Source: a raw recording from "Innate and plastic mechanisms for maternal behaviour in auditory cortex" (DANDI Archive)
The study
The authors image calcium in excitatory or inhibitory neurons of the auditory cortex of female mice while playing pure tones, recorded pup distress calls, or calls morphed in tempo. They ask how much of the cortex's sensitivity to pup calls is innate and how experience with pups and oxytocin shape it.

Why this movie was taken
It is one of many recordings made to compare responses to different sounds between animals with different pup experience; it was not chosen for what it shows and may be uneventful. Mouse EV27 (C57BL/6) is a virgin female co-housed with a mother and litter. One grey panel shows two-photon imaging of a calcium indicator (type not recorded) in excitatory neurons of the left auditory cortex in vivo; a cell brightens as calcium rises with firing. Prototypical calls (most common interval between syllables) and non-prototypical calls were played, but sound times are not stored, so no change can be tied to a sound. The clip is an excerpt (raw frames 889-1122 of 1220), 232 frames about 0.26 s apart, 0 to 59.14 s. A 3-frame running mean (0.8 s) and slight smoothing blur fast events. Contrast is fixed (gamma 0.7); motion and bleaching are uncorrected. Scale is not recorded; the view may be rotated or mirrored.

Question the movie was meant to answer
Do excitatory neurons in this field change calcium while pup calls are played, and if so which cells, when and how strongly?

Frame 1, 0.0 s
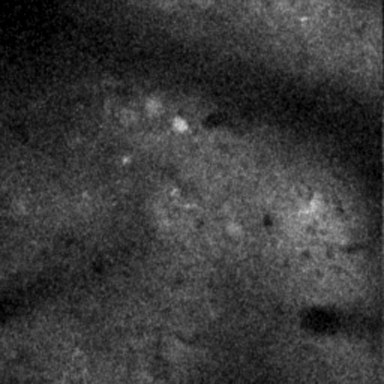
Excitatory neurons of the auditory cortex take in sound-driven input from the thalamus and from neighbouring cortical cells. When one fires, voltage-gated channels admit calcium, which binds the indicator and brightens the cell, then is pumped out over hundreds of milliseconds or longer. In mouse auditory cortex generally, firing is sparse and local inhibition keeps many cells quiet even during sound. The recording asks whether neurons in this co-housed virgin respond while pup calls play, though without sound times any response here can only be called activity.

At the start, most of the population appears to be at low calcium. One compact, soma-sized profile stands well above the tissue, a few neighbours are fainter and blurred, probably lying partly out of focus, and short bright threads look like dendrites or axons. The diffuse glow between them is probably neuropil, the mesh of indicator-filled processes. The broad dark bands are probably shadows of surface vessels, and the small dark spots could be vessels in cross-section or unlabelled cells, so silence there cannot be read as inactivity. A single frame cannot tell whether the bright soma is firing now, expresses more indicator, or is an unhealthy cell with chronically high calcium; a later decline would favour firing.

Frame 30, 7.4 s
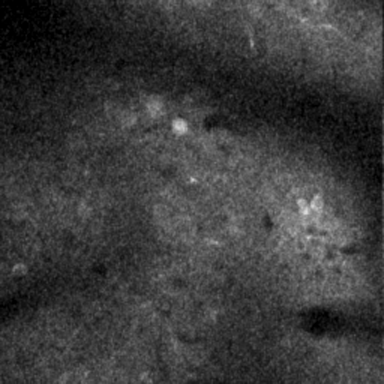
After several quiet seconds, a few excitatory neurons raise their calcium, probably by firing. By 7.4 s a soma in the bright patch has lit up as a ring beside a neighbour that was already partly visible, and a second, fainter ring appears far away near the opposite edge. The rings fit cytoplasmic indicator kept out of the nucleus. Thin processes flash at 6.1 s and different ones at 7.4 s, probably calcium entering separate dendrites or axons, while a faint soma near the centre has faded since the start. The activity is sparse and scattered, not a shared population response. A small focus shift could also reveal new cells, but the vessel shadows and bright soma stay nearly unchanged, so it is unlikely to explain everything.

That bright soma holds steady for 7.4 s and looks filled, which now favours strong expression or chronically high calcium over a brief burst.

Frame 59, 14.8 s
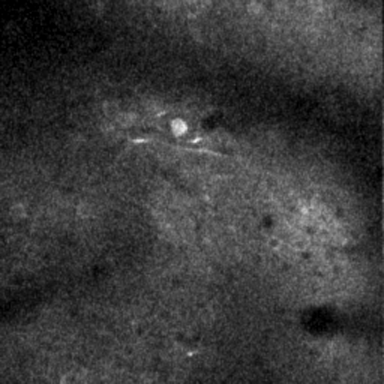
The sparse activity moves to other cells: the earlier pair fades into the bright patch and the distant ring is lost by about 11 s, as expected when firing stops and calcium is pumped out. Near 8 s two long diverging processes light far from the bright soma, with a faint soma near where they converge. The processes have gone by about 8.7 s while the soma lingers, so this is probably one neuron briefly showing its dendrites. A different neuron, at the edge of the vessel shadow, lights up from about 8.2 s with a thin process leaving its soma, peaks near 9.7 s, then dims through 12.3 s. Calcium therefore probably rose in both soma and dendrite, as when action potentials spread back into the dendrites.

Fine processes elsewhere flash at 10.0 s and have mostly faded by 11.3 s. A long process passing beside the steady bright soma lights from 13.3 s and peaks near 14.1 s. A short segment nearby follows about half a second behind, peaking near 14.4 s, and both are fading by 14.8 s. These are probably dendrites (axons are possible) active in repeated bursts. The bright soma does not brighten with the long process, which therefore probably belongs to another neuron.

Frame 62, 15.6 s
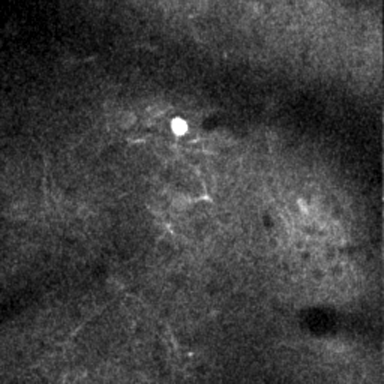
The bright soma fires its first clear burst, and activity rises through the surrounding tissue with it. The soma climbs from about 14.8 s and saturates the display by 15.4 s, as a short process appears below it, probably one of its dendrites. Over the same 0.8 s a branched process lights up nearer the centre, ending in a blurred soma-sized patch, and fine threads emerge across distant parts of the field. The diffuse glow also rises, by roughly 3 to 6% in the tissue and visibly even within the vessel shadows. That fits calcium entering the dense mesh of dendrites and axons in and above this plane, though a change in overall light level is not excluded. Shared input, from sound or from spontaneous network activity, could recruit all of these together.

The small dark spots keep their positions and contrast, so the imaging plane has changed little and a focus shift is an unlikely cause. The long process beside the soma fades meanwhile, but it had been declining since about 14.1 s, so it is probably just clearing calcium. A soma that rises this steeply from a steady level is probably firing rather than only chronically loaded, although its high baseline remains unexplained.

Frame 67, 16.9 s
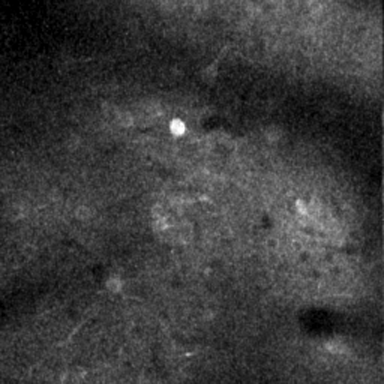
The neurons recruited a second ago now clear their calcium while two more become visible. The saturated soma dims over about 1.3 s and loses the short process below it, and the branched process near the centre fades with the threads beside the soma, as expected after a burst. The soma, the bright patch and a distant process all move slightly in the same direction from about 16.2 s, by less than a tenth of a soma width. The dark spots keep their contrast, so this is mainly a sideways slide that begins after the activity rose and does not explain it.

Far from the bright soma, the two diverging processes seen near 8 s light again and peak near 16.1 s, then fade, while the soma where they converge emerges by 15.9 s, peaks near 16.4 s and stays visible as a faint ring. Dendrites emptying before the cell body would give this order; imaging of deeper cortical pyramidal cells elsewhere also found slower calcium kinetics in somata than in dendrites [PMC6974354]. The same pattern twice points to one neuron firing repeatedly, though the processes cannot be traced to the soma. By 16.9 s a faint soma with a process also appears within the vessel shadow, probably another cell beginning to fire.

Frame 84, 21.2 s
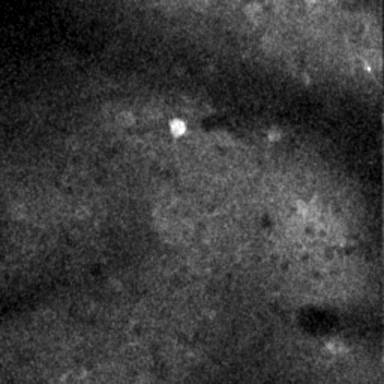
Individual neurons and processes continue to change calcium at different times. The clearest case is a short process near the centre: it lights up by 17.4 s, peaks near 18.2 s, then fades in place, halving in about 1.3 s, until barely visible at 21.2 s. Two long, thin processes extending away from the same region light faintly with it near 17.7 s and go sooner. This quick rise and slower decay fit calcium entering during a burst of activity and then being cleared. They are probably dendrites, though axons are possible, and no parent soma is clear.

The bright soma saturates again between 18.4 and 18.9 s and declines from about 20 s, while the central process simply keeps fading. With the surrounding dark spots unchanged, this second steep rise is probably another burst and weakens my steady-loading reading.

Elsewhere, a soma beyond the vessel shadow emerges by 18.4 s, peaks just before 19 s and then fades slowly, as does the distant ring. The soma at the shadow's edge that fired near 9 s brightens again from about 19.2 s. A soma beside the large dark vessel-like patch peaks near 20.0 s, when the long process below the bright soma also flashes again.

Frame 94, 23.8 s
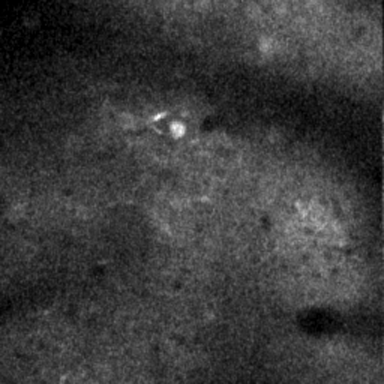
A branched process beside the bright soma probably takes in calcium during sustained activity. Its upper arm appears by 21.8 s. The lower arm follows faintly at 22.0 s, and both are strong at 22.5 to 23.0 s, joining on the side away from the soma. That shape suggests one dendrite forking around the cell. By 23.8 s the upper arm's farther segment has nearly gone while the rest persists, so it either clears calcium faster or belongs to a separate thin process. The soma slowly dims as the fork brightens, so the two change independently, and the fork probably belongs to another neuron.

Other processes join briefly: two short ones near the centre by 22.5 s and, by 23.0 s, the long one nearer the soma, now active for a third time. All are largely gone by 23.8 s. The soma at the shadow's edge falls steadily from about 21.2 s, and the blurred soma beyond the shadow rises again by 23.0 s, before its earlier signal had fully cleared. Several processes are thus active close together in time. The dark spots keep their contrast, so clearance explains the late losses better than motion.

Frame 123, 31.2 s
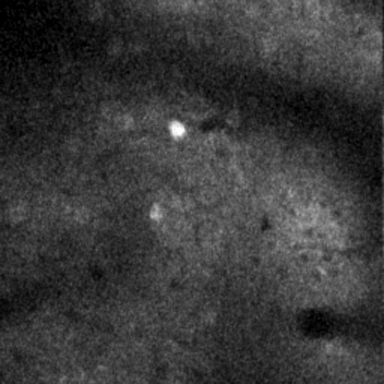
The bright soma probably fires a strong burst here, with calcium also entering one of its own dendrites. It is relatively dim at 25.1 s, saturates by 25.9 s as a short process reappears directly below it, and dims by 31.2 s. The process peaks near 26.1 s and fades by 27.6 s while the soma stays bright, as expected if the thin dendrite clears calcium faster. The same pairing occurred at 15.6 s. The soma's saturated area shrinks to 28.9 s and then expands again near 29.7 s, which suggests a second, smaller bout of firing. This weakens my steady-loading reading, although a high baseline remains.

Other neurons act at different times. Near 24.6 s the branched process near the centre lights again with its blurred soma-sized patch, while the bright soma is dim, so this is probably a separate neuron. A short segment below the bright soma flashes with it. A bright, probably cellular structure rises at the field's edge by 25.3 s. The fork fades over several seconds, to about a fifth of its peak rise by 26.9 s. The long process below the soma lights along its length by 27.6 s and fades by 30.0 s, again without joining the cell. A soma near the centre appears from 29.4 s with thin processes above and below, probably its dendrites, peaks near 30.2 s and is fading by 31.2 s. Activity thus remains mostly staggered.

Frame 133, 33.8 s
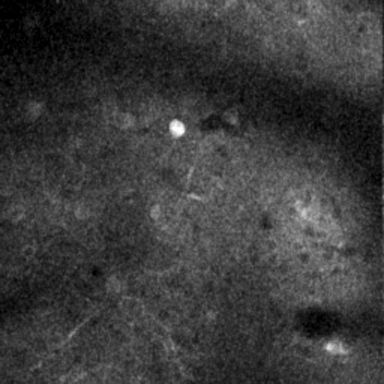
Excitatory neurons keep taking turns here, followed by a cluster of rises that probably reflects firing. A soma at the vessel shadow's edge, across a dark spot from the bright soma, brightens from about 31.2 s, peaks near 32.3 s and then decays, halving in about 1.3 s. A process in line with it lights alongside and fades by 32.5 s, probably its dendrite clearing calcium faster, though the link is not continuous. The soma near the centre declines slowly to a dim ring.

The bright soma climbs again from 31.7 to 33.0 s, then begins to fall. The soma beside the large dark vessel-like patch, which also peaked near 20 s, brightens steadily from 33.0 to 33.8 s, a good candidate for renewed firing.

By 33.3 s, the two long diverging processes light again far from the bright soma, and the faint soma where they converge is visible at 33.8 s. This is the pattern seen near 8 and 16.1 s, so it is probably the same neuron. Other fine processes emerge at 33.8 s. The dark spots hold their positions and contrast through this, so a returning focal plane is an unlikely explanation.

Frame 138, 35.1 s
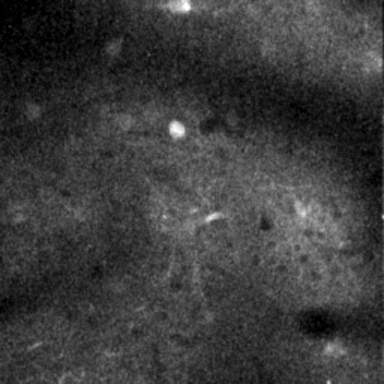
Different neurons hand activity over here: earlier cells clear their calcium while others begin to rise. The diverging processes fade by 34.3 s while the faint soma between them lingers, as faster clearance from thin dendrites would predict. The soma beside the large vessel-like patch peaks near 34.0 s and then decays, and the soma near the centre finishes the smooth decline it began after 30 s. The tissue also slides sideways by less than a tenth of a soma width, and a small depth change cannot be fully excluded near 35 s, but these gradual decays do not need one.

The clearest new activity is the short, slightly curved process near the centre, visible faintly by 34.6 s and strong by 35.1 s as a differently angled one nearby disappears. It is in the same place as the process that peaked near 18.2 s, and two long thin processes again appear with it, so one neuron probably fires again. A faint soma appears inside the vessel shadow by 34.3 s, and a soma in the bright patch begins to rise. The very bright, probably cellular structure at the field's edge, seen at 25.3 s, rises again from 34.8 s, by far more than the slide explains. The bright soma slowly dims, with no new burst.

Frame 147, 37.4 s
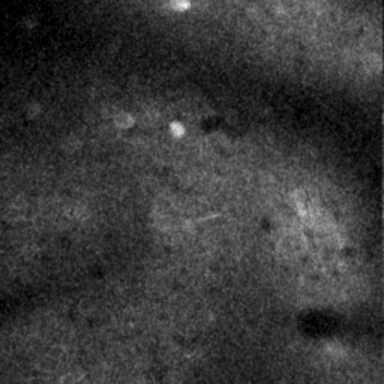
Activity in the short process near the centre probably ends here, and its calcium is then cleared. The process peaks near 35.6 s and declines in place, halving in about 1 s, to a faint line at 37.4 s, a smooth decay that fits a dendrite after a burst. Its parent soma remains unidentified. Two long processes extending from the central region away from the bright soma, and a short one far away, also peak near 35.3 s but are largely gone by about 36 s, probably because thinner branches clear calcium faster.

Two somata then become the best candidates for firing. One beside the bright soma emerges as a clear ring by 36.6 s, peaks near 37.1 s and is already falling at 37.4 s. Another in the bright patch, rising since about 34 s, peaks near 36.2 s and dims by 37.4 s. Some dark spots around it change contrast near 37 s, so focus may contribute there. The structure at the field's edge decays slowly from 35.6 s, and the bright soma keeps dimming, with no new burst evident. Activity therefore stays sparse and staggered.

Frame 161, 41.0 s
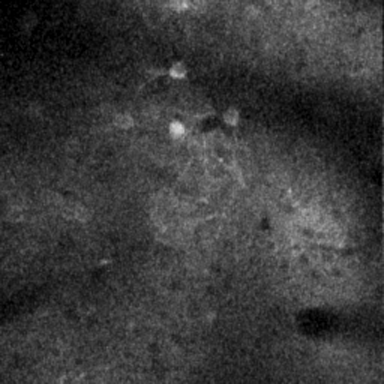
Two neighbouring excitatory neurons probably begin firing almost together, the clearest near-coincident somatic activity so far. One lies within the vessel shadow. The other lies just across a dark spot from the bright soma and is the cell that fired near 32 s. Both are absent at 39.7 s, faint by 40.5 s and clear at 41.0 s. The first now shows two thin processes leaving its soma, and fine threads emerge below the second, so calcium has probably risen in dendrites too, although not every thread can be traced to a cell. Shared input or chance could explain the timing. The bright soma keeps its position and changes little, and the dark spots hold their contrast, which favours firing over a shift in depth.

Earlier, the branched process near the centre, the one lit at 15.6 and 24.6 s, peaks near 38.4 s with its blurred patch and declines over about 2 s, as expected when a dendrite clears calcium after activity. The bright soma is not bursting at that time, which again suggests a separate neuron. The ring lit at 37.4 s fades within about a second and remains faint.

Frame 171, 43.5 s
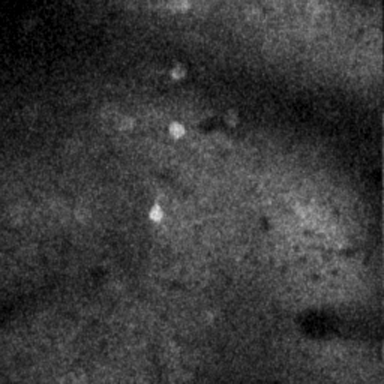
The neuron near the centre that was active at 30 s probably starts a much stronger burst just as the pair active at 41.0 s winds down. Its soma is barely visible at 42.8 s, clear at 43.0 s and nearly as bright as the steady bright soma by 43.5 s. It tapers into a short process on one side, probably a dendrite leaving the cell. The bright soma and nearby dark spot change little meanwhile, so calcium entry explains this rise better than a depth shift.

In the earlier pair, the soma across the dark spot fades steadily to a faint ring. The one in the vessel shadow peaks near 41.4 s, falls only slightly to 42.8 s, then dims; its curved process is lost by about 41.7 s and the straighter one by 43.5 s. The fine threads below the pair also vanish by about 42.2 s. This order fits faster calcium clearance from thin dendrites than from somata. The two cells thus rose together but decayed at different rates, perhaps because one kept firing for longer.

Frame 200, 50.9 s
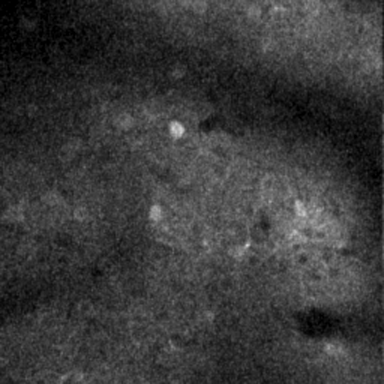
The neuron near the centre completes its strong burst and then slowly clears its calcium, the clearest full somatic response so far. Its soma saturates by 44.0 s and stays so to about 45.6 s, with calcium visible in a process leaving one side and in faint threads on the other, probably dendrites. The threads are gone by 46.1 s, while the soma declines over about 5 s and remains dimly visible at 50.9 s. A thin dendrite's faster clearance fits that order. A small second rise near 48.6 s interrupts the fall, so some continued firing probably prolongs the tail.

The bright soma also rises from about 44 s, peaks at 45.0 s and dims by 46.1 s, well after the central neuron began to rise, so the two overlap but did not start together. A short process beside the central neuron flashes at 46.1 s, and a separate one farther away, also lit near 10 and 27 s, peaks near 47 s and fades in place by 50.9 s, probably another dendrite.

The neuron in the vessel shadow keeps fading. At 50.9 s a new process and a bright spot emerge in and near the bright patch, probably the start of further activity, since the dark spots there keep their contrast.

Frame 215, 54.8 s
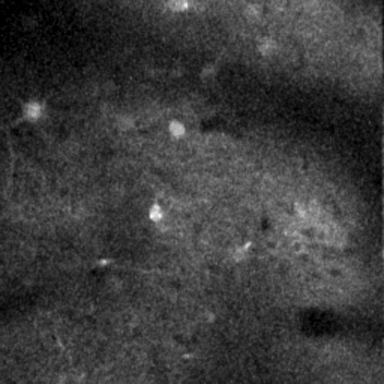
Excitatory neurons probably burst in turn here, and then many begin to rise almost together. At 51.7 s the two diverging processes light far from the bright soma, with the faint soma near where they converge. The processes have nearly gone by 52.4 s, while the soma lingers beyond 52.7 s. This is the fourth clear appearance of the pattern seen near 8, 16.1 and 33.5 s, now with the bright soma steady, so recurrent firing by one neuron is likely, although the processes still cannot be traced to that soma.

The branched process near the centre peaks at 52.2 s with its blurred soma-sized patch and fades in place over about 2 s, again without the bright soma.

From 53.5 s the recruitment broadens. The structure at the field's edge and a process near the bright patch rise first; the central neuron, dim at 53.5 s, brightens strongly by 54.8 s in a third burst; and a distant soma with a fine process emerges over the same second. A process lit near 47 s and somata in and beyond the vessel shadow follow by 54.8 s. These onsets fall within little more than a second, closer together than at any earlier time. Dark spots are stable, so shared input, from sound or from within the cortex, is more likely than a depth shift.

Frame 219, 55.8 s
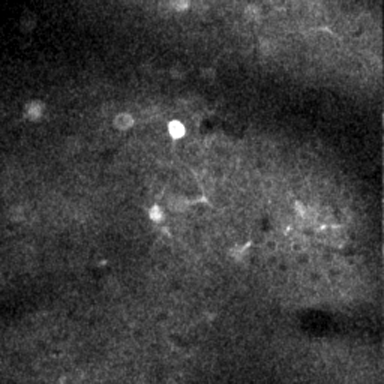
The bright soma probably fires another burst here, joining a wave of activity that is spreading to more neurons. It holds nearly steady to 55.3 s, then climbs to saturation by 55.8 s as the short process directly below it returns, the pairing seen at 15.6 and 26.1 s. At 55.6 s its rim stands out against a slightly darker centre, as when indicator stays out of the nucleus, which weakens my early reading of a filled, chronically loaded cell; nucleus-filled cells are the ones linked to impaired calcium signals with some indicators [PMC9699699].

The branched process near the centre also lights by 55.8 s, ending at its blurred, soma-sized patch beside the still-bright central neuron. That neuron fired alone at 52.2 s, so it now fires with the bright soma rather than because of it. The soma beside the bright soma brightens into a ring, as it did at 37.1 s, and short bright segments appear in the bright patch.

Meanwhile, the distant soma dims from its 55.0 s peak and its fine process goes first, as calcium clears. Cells are thus gaining and losing calcium at the same time, but the dark spots stay sharp and in place, so these are probably separate responses rather than a change of focus.

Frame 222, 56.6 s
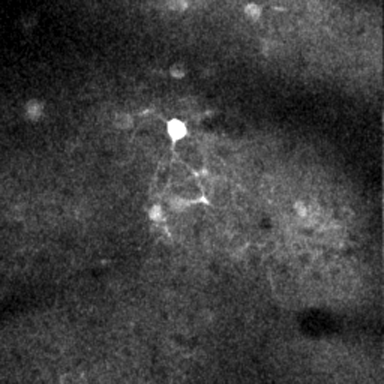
The bright soma continues its strong burst, with calcium now visible well out into its dendrites. The process below it thickens by 56.1 s and leads to diverging thin branches, which persist to 56.6 s. On the side facing the ring-shaped soma, another process brightens and appears to reach the cell by 56.6 s. A soma with several lit dendrites fits back-propagating action potentials and argues strongly against chronic loading alone, although its saturation hides the peak. In deeper cortical pyramidal cells, signals coupled from soma to distant dendrites were linked to high-frequency firing or strong dendritic input [PMC6974354], so this burst is probably stronger than the earlier ones.

One branch meets the branched process near the centre, which brightens too and widens into the soma-sized patch. That process has lit by itself before, so it is probably a second neuron whose dendrite crosses or overlaps the first; contact cannot be established here.

Other cells keep their own timing. The ring-shaped soma fades within a second of its peak, as it did after 37.1 s, while the neuron in the vessel shadow and a soma beyond it rise between 56 and 57 s. Bright segments in the bright patch are lost, and the central neuron dims only slightly.

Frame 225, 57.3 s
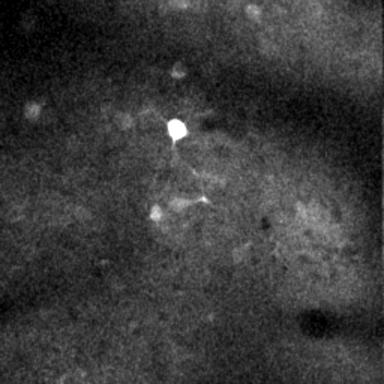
The bright soma's burst is probably ending in its dendrites, where calcium falls before any decline can be seen in the cell body. The diverging branches below it thin from 56.8 s and are mostly lost by 57.3 s, leaving the short stump at the soma and part of one branch. The process toward the ring-shaped soma fades too. Thin dendrites generally clear calcium faster because of their large surface for their volume, but the soma is still saturated, so its own decline could be hidden.

The soma-sized patch near the centre stays lit and tapers into the branched process, while the link from its fork toward the bright soma's branch becomes very faint. This supports a second neuron with its own dendrite.

The central neuron also loses its thin process while its soma persists, and the neuron in the vessel shadow holds its new level. A soma in the bright patch fades into the neuropil, and a distant process beyond the vessel shadow disappears in the same 0.7 s. With the dark spots unchanged, these shared losses probably mean that the whole group of recently active cells is falling silent together.

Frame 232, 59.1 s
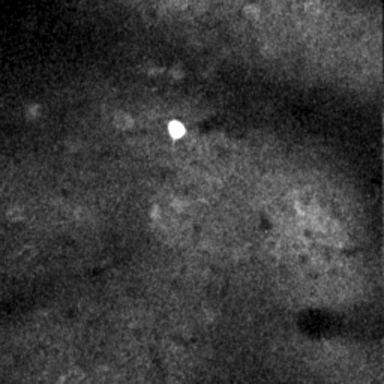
The active neurons are probably clearing calcium after the burst, with thin dendrites emptying before cell bodies. The remaining branch below the bright soma is lost by 57.9 s, and the stump shrinks to a faint nub. The soma itself stays saturated, but its saturated area narrows by roughly a sixth, so its calcium has probably begun to fall.

The branched process near the centre fades gradually from its bright fork, leaving a dim trace beside the soma-sized patch by 59.1 s. The central neuron also falls to a faint outline, and the soma in the vessel shadow dims. This gradual loss, at different rates in each cell and with the dark spots unchanged, fits calcium clearance.

The excerpt thus ends with few cells clearly active. Across it, excitatory neurons showed probable sparse bursts, mostly staggered but joined by many cells together near 54 to 56 s, and without sound times none can be called a response to pup calls.

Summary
Excitatory neurons of the auditory cortex integrate thalamic and local input. When they fire, calcium enters, brightens the indicator and is then cleared. Here, most of the visible population stayed dim while scattered cells and processes fired, most of them at different times and several repeatedly. One soma, bright from the start, rose steeply and fell again several times (near 15.4, 19, 26, 45 and 55.8 s). In the last episode its dendrites lit at about 56 s and mostly faded by 57.3 s, so it fires rather than being only chronically loaded. A second neuron, with a branched dendrite near the centre, lit at 15.6, 24.6, 38.4, 52.2 and 56.3 s, three of these without the bright soma. Two neurons rose together at about 41 s. A central neuron gave the clearest full response, rising at 43 s, saturating by 44.0 s and declining over about 5 s; it also fired at 30 and 54.8 s. Near 54 to 56 s many cells were recruited within about two seconds. Thin processes generally faded before somata, as expected from faster clearance. The tissue slid sideways slightly, but small dark spots kept their places and contrast, so depth shifts probably explain little; near 35 to 37 s they cannot be fully excluded.

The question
The movie answers this partly. Some neurons change calcium during the recording, but nothing shows that calls caused it. The central neuron is the strongest case (43.0 to 50.9 s, also at 30 and 54.8 s), going from barely visible to saturation while its surroundings stayed stable. The bright soma rises repeatedly (dim at 54.8 s, saturated at 56.1 s), the vessel-shadow neuron rises by 41.0 s and again near 56 s, and a process near the centre is bright at 18.2 and 35.6 s. Display saturation hides the peak sizes of the brightest two cells. Without sound times, call responses, call preference and any effect of co-housing cannot be judged.

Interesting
1. The bright soma repeatedly brightens with the short process below it (15.6, 26.1 and 55.8 s), and at about 56 s several branches light too. This could be back-propagating action potentials during bursts. I am fairly confident, because the surrounding tissue stayed in focus. Faster volumetric imaging with targeted electrical recording would test it.

2. Two diverging processes light around the same faint soma near 8, 16.1, 33.5 and 51.7 s, and more weakly near 43 s, at intervals of about 8 to 18 s. This could be a recurring response to one repeated stimulus or spontaneous bursting. I am confident it recurs, but not why, because the field as a whole shows no regular rhythm. Aligning the full recording to sound times, with silent controls, would separate these.

3. Many cells begin to rise together near 54 s, more than expected if each kept its own timing by chance, and near 15.6 s a burst comes with a diffuse rise of calcium signal across the tissue. Sound, arousal or spontaneous network activity could recruit them. At 15.6 s the slight tissue slide followed the rise, and near 54 to 56 s there was no unusual movement, so motion is an unlikely cause. Recording pupil, locomotion and sound times together would distinguish the others.

